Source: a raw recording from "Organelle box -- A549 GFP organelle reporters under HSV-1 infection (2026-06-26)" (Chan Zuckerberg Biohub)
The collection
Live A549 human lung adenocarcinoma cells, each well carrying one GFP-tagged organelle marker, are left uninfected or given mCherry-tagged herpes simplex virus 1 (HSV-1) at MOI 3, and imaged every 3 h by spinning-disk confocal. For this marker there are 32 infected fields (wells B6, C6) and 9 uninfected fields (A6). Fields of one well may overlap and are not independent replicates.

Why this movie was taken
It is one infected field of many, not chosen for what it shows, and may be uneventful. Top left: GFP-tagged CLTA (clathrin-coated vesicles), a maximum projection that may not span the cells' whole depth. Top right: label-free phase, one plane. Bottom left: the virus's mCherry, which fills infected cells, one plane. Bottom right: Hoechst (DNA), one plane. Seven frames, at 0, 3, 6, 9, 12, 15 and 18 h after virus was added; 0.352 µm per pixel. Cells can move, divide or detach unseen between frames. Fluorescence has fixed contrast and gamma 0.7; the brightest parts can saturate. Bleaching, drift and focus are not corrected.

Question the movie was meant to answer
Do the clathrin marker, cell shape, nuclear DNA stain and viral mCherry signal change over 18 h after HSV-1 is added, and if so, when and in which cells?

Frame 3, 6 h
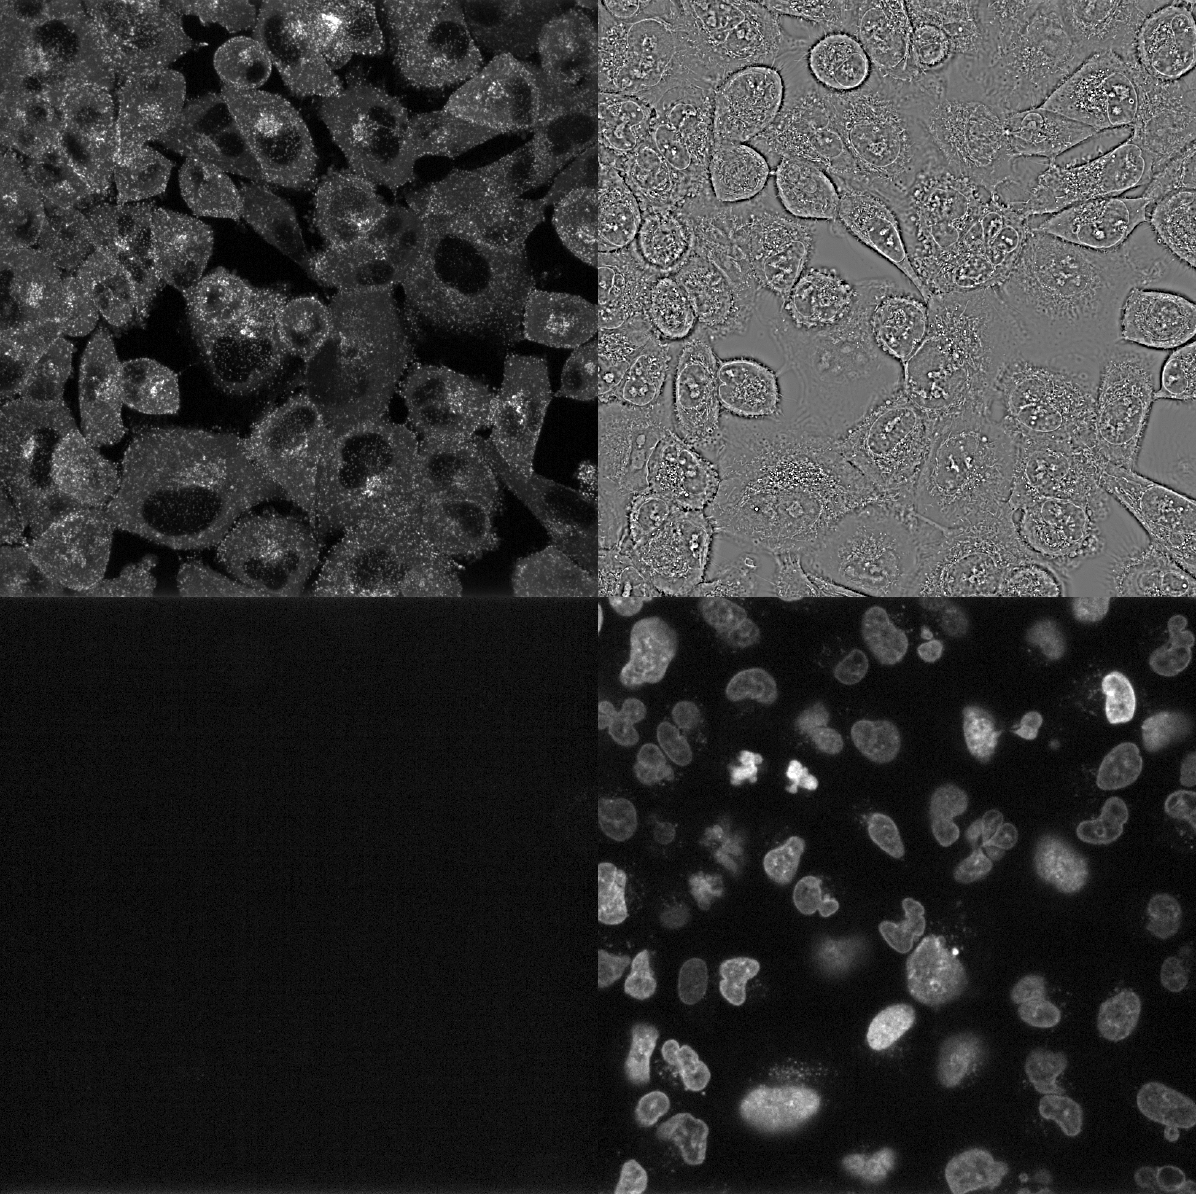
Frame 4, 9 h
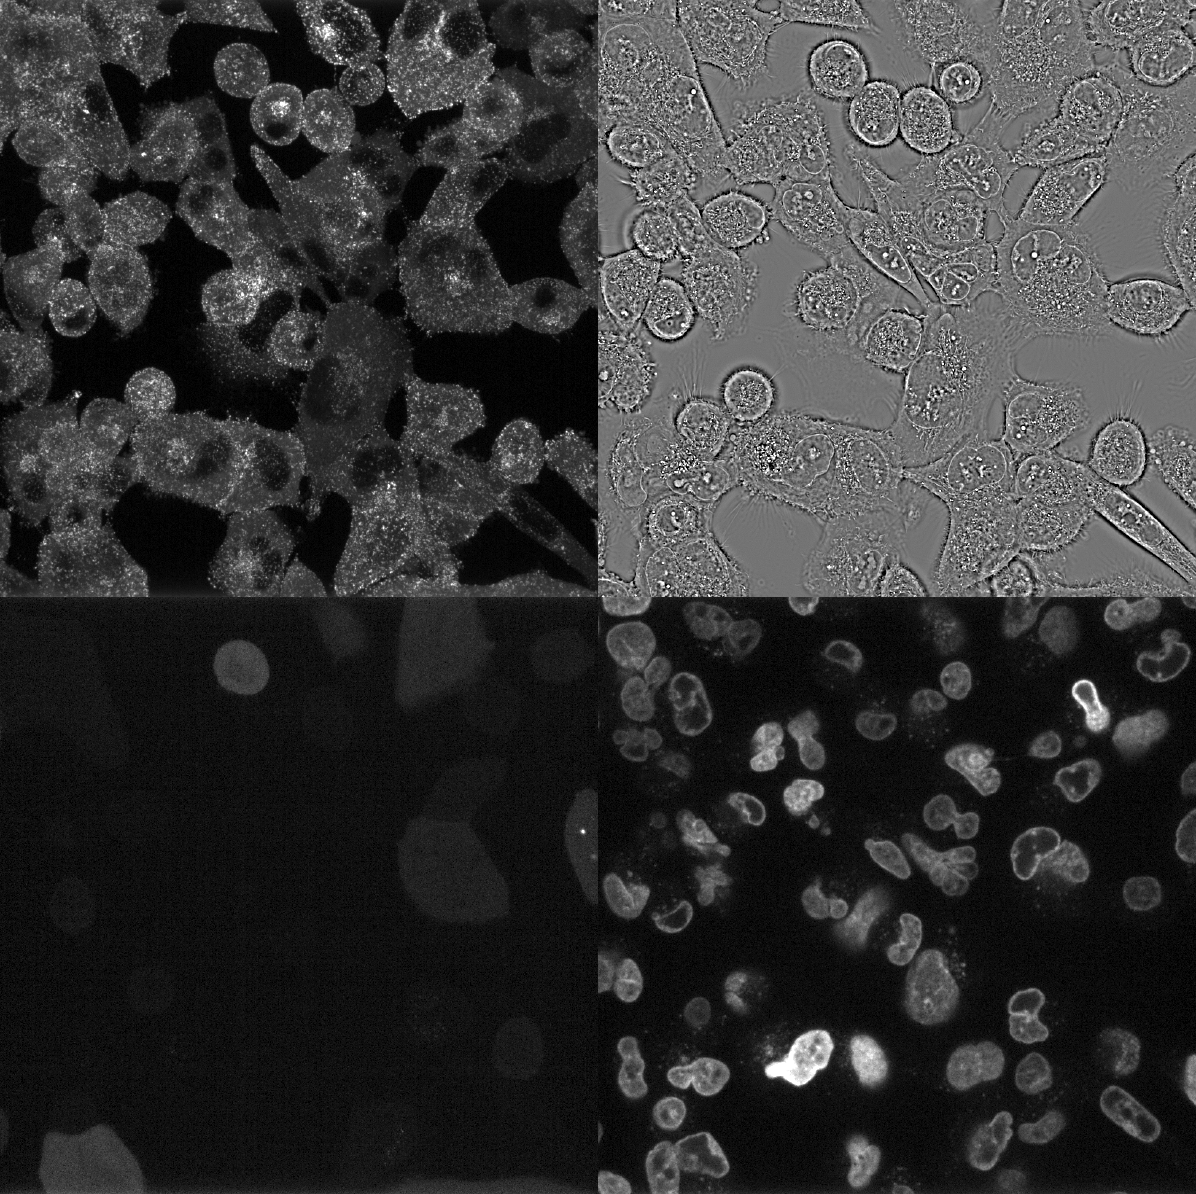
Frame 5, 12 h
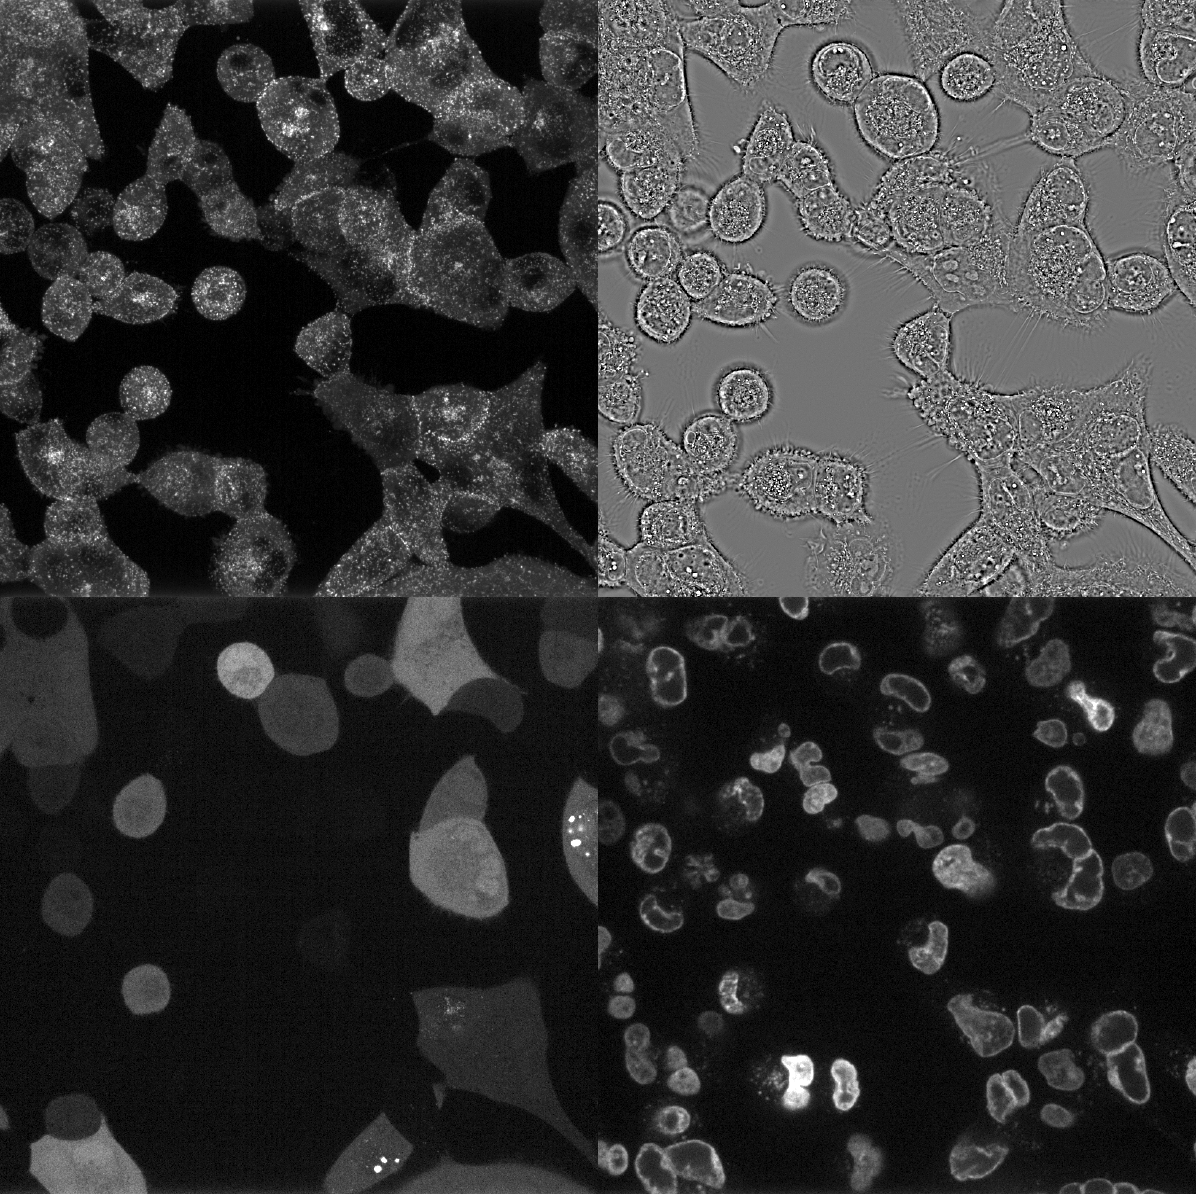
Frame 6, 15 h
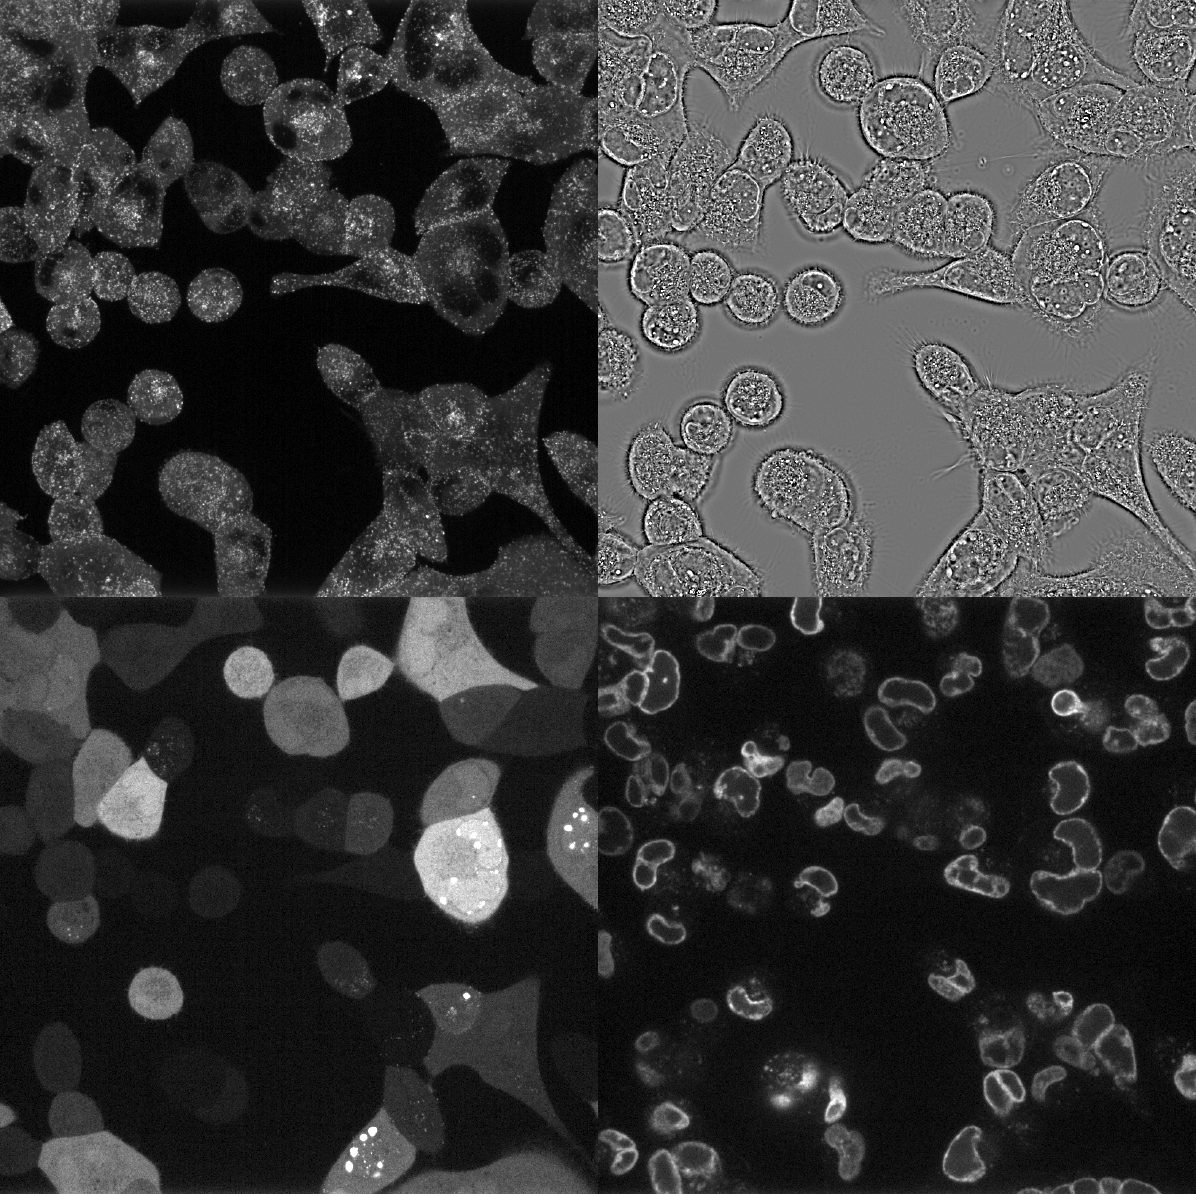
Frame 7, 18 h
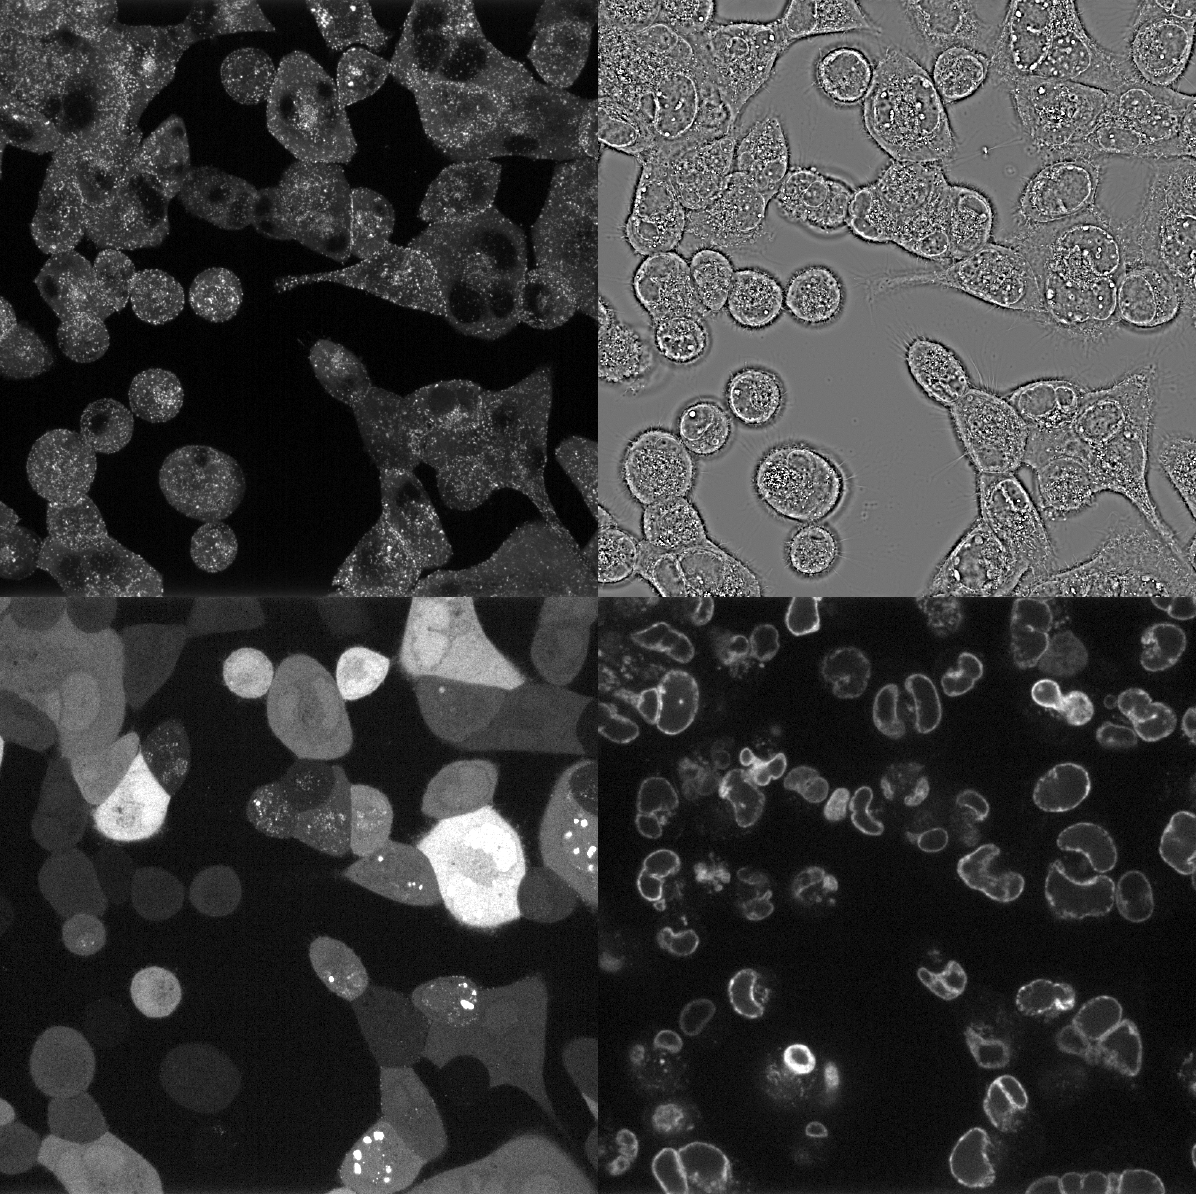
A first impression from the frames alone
MCherry spots take two forms, a few large bodies or many fine specks, independently of overall expression. Seen: intense spots are present in the edge cell at 9 h while its diffuse signal is low. Large bodies become more numerous or bigger by 15 h in and around hollow nuclei of some cells, whereas dim cells in the central cluster carry many fine specks at 15-18 h. Several bright cells lack obvious spots at 12 h. Inference: the two forms could be stages of one process, nuclear versus cytoplasmic sites, replication or assembly compartments, or aggregates of the tagged protein. Spots in dim cells argue against simple concentration-driven aggregation as the only cause. The background describes only a cell-filling mCherry signal and does not explain the spots.

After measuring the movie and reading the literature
Red viral-reporter spots in some herpes-infected cells
In roughly one in five infected cells at 18 h (37 to 52 of 206 outlined cell regions, depending on the threshold), the red herpes reporter, which otherwise fills the cell, also gathers into bright bodies about 2 µm wide, mostly at or just inside the edge of the nucleus; brighter cells have them somewhat more often, and the two uninfected fields opened show none that persist.

The cause cannot be tested here: the virus construct is not described, there is no marker for the spots, and mCherry is one plane. Two parts of the first reader's claim also failed my checks.

First, independence of expression. My first analysis agreed with it (rho near zero in 11 of 12 field-times). Planted test spots then showed that the detector missed specks in bright cells: recovery fell from 84% to 0%, and for bodies from 100% to 37%. With a fixed threshold the relation is weak but positive in all 8 field-times, and large bodies occur in 10 of 91 of the dimmest regions against 28 of 88 bright ones. Brightness therefore contributes but does not decide: most bright regions have no body and some dim ones do. Second, two forms. Sizes form one continuum. In 3 of 6 main-movie positions specks come before bodies; in others bodies come first or specks remain. Cells move between frames, so this is suggestive only.

What stands is that HSV-1 infected cells gather the reporter into spots. Detections rise from 1 per frame at 6 h to 101 at 18 h in the main movie and reach 68-126 in three other infected fields from two wells; two uninfected fields give 6 in 14 frames. At 18 h, 37 of 206 outlined regions hold a large body, or 52 of 206 with the fixed threshold. Large bodies are about 2.3 µm wide and three times brighter than their surroundings.

Infected nuclei have their DNA pushed to a thin rim. Of 30 randomly drawn bodies I placed about 11 inside it, 15 on it, 2 outside and 2 unclear, not blind. An automatic test is only moderately discriminating: 63% against 35-41% of random points. Coincidence with bright label-free structures is present overall (76 of 224 above the 90th percentile, 10% expected) but weak in the main movie (12 of 57, mean percentile 0.55).

Projection cannot explain the spots; saturation hides some, and pixel size merges specks.

The nearest known result is that tagged VP26 capsid protein forms large nuclear aggregates, as wild type does late (PMC3432071). HSV also induces nuclear domains that collect new or misfolded protein (PMC5051704, PMC2752995), though earlier. I infer, at about 0.6, that the large bodies are aggregates or domains of this kind. Cytoplasmic specks may be lysosomal mCherry. The remaining novelty is small: live A549 cells and a cell-filling reporter. Knowing the construct would probably settle it; Hsc70, VP5 and LAMP1 staining would be next.

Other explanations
1. Capsid-tag (VP26-mCherry type) aggregation: matches large, late nuclear bodies; against it, the diffuse signal is nearly equal in nucleus and cytoplasm, whereas VP26 is mainly nuclear. 0.3, a subset of the main reading.
2. Concentration-driven aggregation of the tagged protein: raised from my first draft. For: fixed-threshold rho positive in 8 of 8 field-times, bodies in 10/91 dim against 28/88 bright regions. Against as sole cause: bodies in dim cells and none in 60 of 88 bright ones. 0.3 as a main contributor, overlapping with reading 1.
3. Lysosomal or autophagic mCherry for specks beside the nucleus: LC3-positive mCherry puncta are reported (PMC13399571). Specks have a slightly raised local GFP-CLTA percentile, 0.60, from a projection against one plane. 0.4 for those specks; 0.1 for the bodies, since rim-adjacent bodies could lie outside the nucleus.
4. Virion assembly sites beside the nucleus (gM-mCherry compartment, PMC12716837), if the tag is on a virion protein. 0.2 for specks.
5. Autofluorescence, debris or uptake from lysed neighbours: nearly absent in uninfected and early frames. 0.03 for bodies, 0.1 for specks in dying cells.
6. Dense nuclear structure simply concentrating a freely diffusing reporter: a 3.3x median excess is more than I expect from this (inference). 0.1.

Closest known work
Nearest: PMC3432071 (passages opened). VP26 fluorescent fusions form large nuclear aggregates depending on tag, cell type and time; wild type and mRFP-VP26 do so late. Same: large nuclear bodies in a fraction of cells, late. Differs: fixed Vero and RPE cells, capsid fusion, no reported cell-filling signal. What is left as new: A549, a cell-filling mCherry of unstated design, and the same cells followed live at 3 h steps.
PMC5051704 (passages opened): newly synthesised protein domains coincide with HSV-induced phase-dense nuclear bodies next to replication compartments, later with Hsc70 and ubiquitin. Differs: HPG label, from 2 h, Vero; my phase match is weak.
PMC2752995 (passages opened): VICE domains take in misfolded GFP170*. Differs: 6 h, fixed, transfected client.
PMC12716837 (passages opened): gM-mCherry juxtanuclear compartment. Differs: membrane fusion.
PMC6681629 (passages opened): homogeneous proteinaceous structures in nuclei and cytoplasm with Us3-deleted virus. Differs: mutant, EM.
PMC13399571 (passages opened): mCherry puncta with LC3 in HeLa and HepG2, no virus.
PMC3116869 (abstract only): VP26-mRFP accumulates in nuclei with PRV.

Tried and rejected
Near-zero expression correlation: rejected after planted spots showed brightness-dependent detection. Ring-control phase result: replaced by the Hoechst-matched control. Filled Hoechst mask: merges crowded nuclei and cytoplasm, not used. Two size classes: looked for, not seen. Speck overlap with clathrin: weak, projection against plane. Runs 15, 27 and 38 gave no usable result and were rerun (19, 32, 39). Last literature search refused.
Could processing make the spots? mCherry is one plane, so projection cannot. Downsizing can merge neighbouring specks and limits their size; gamma was inverted before measuring; fixed contrast saturates (up to 0.73 of a large body's pixels in the edge cell), so body brightness is a lower bound and spots in the brightest cell are lost at 18 h. One plane can miss spots and cannot separate inner from outer rim.

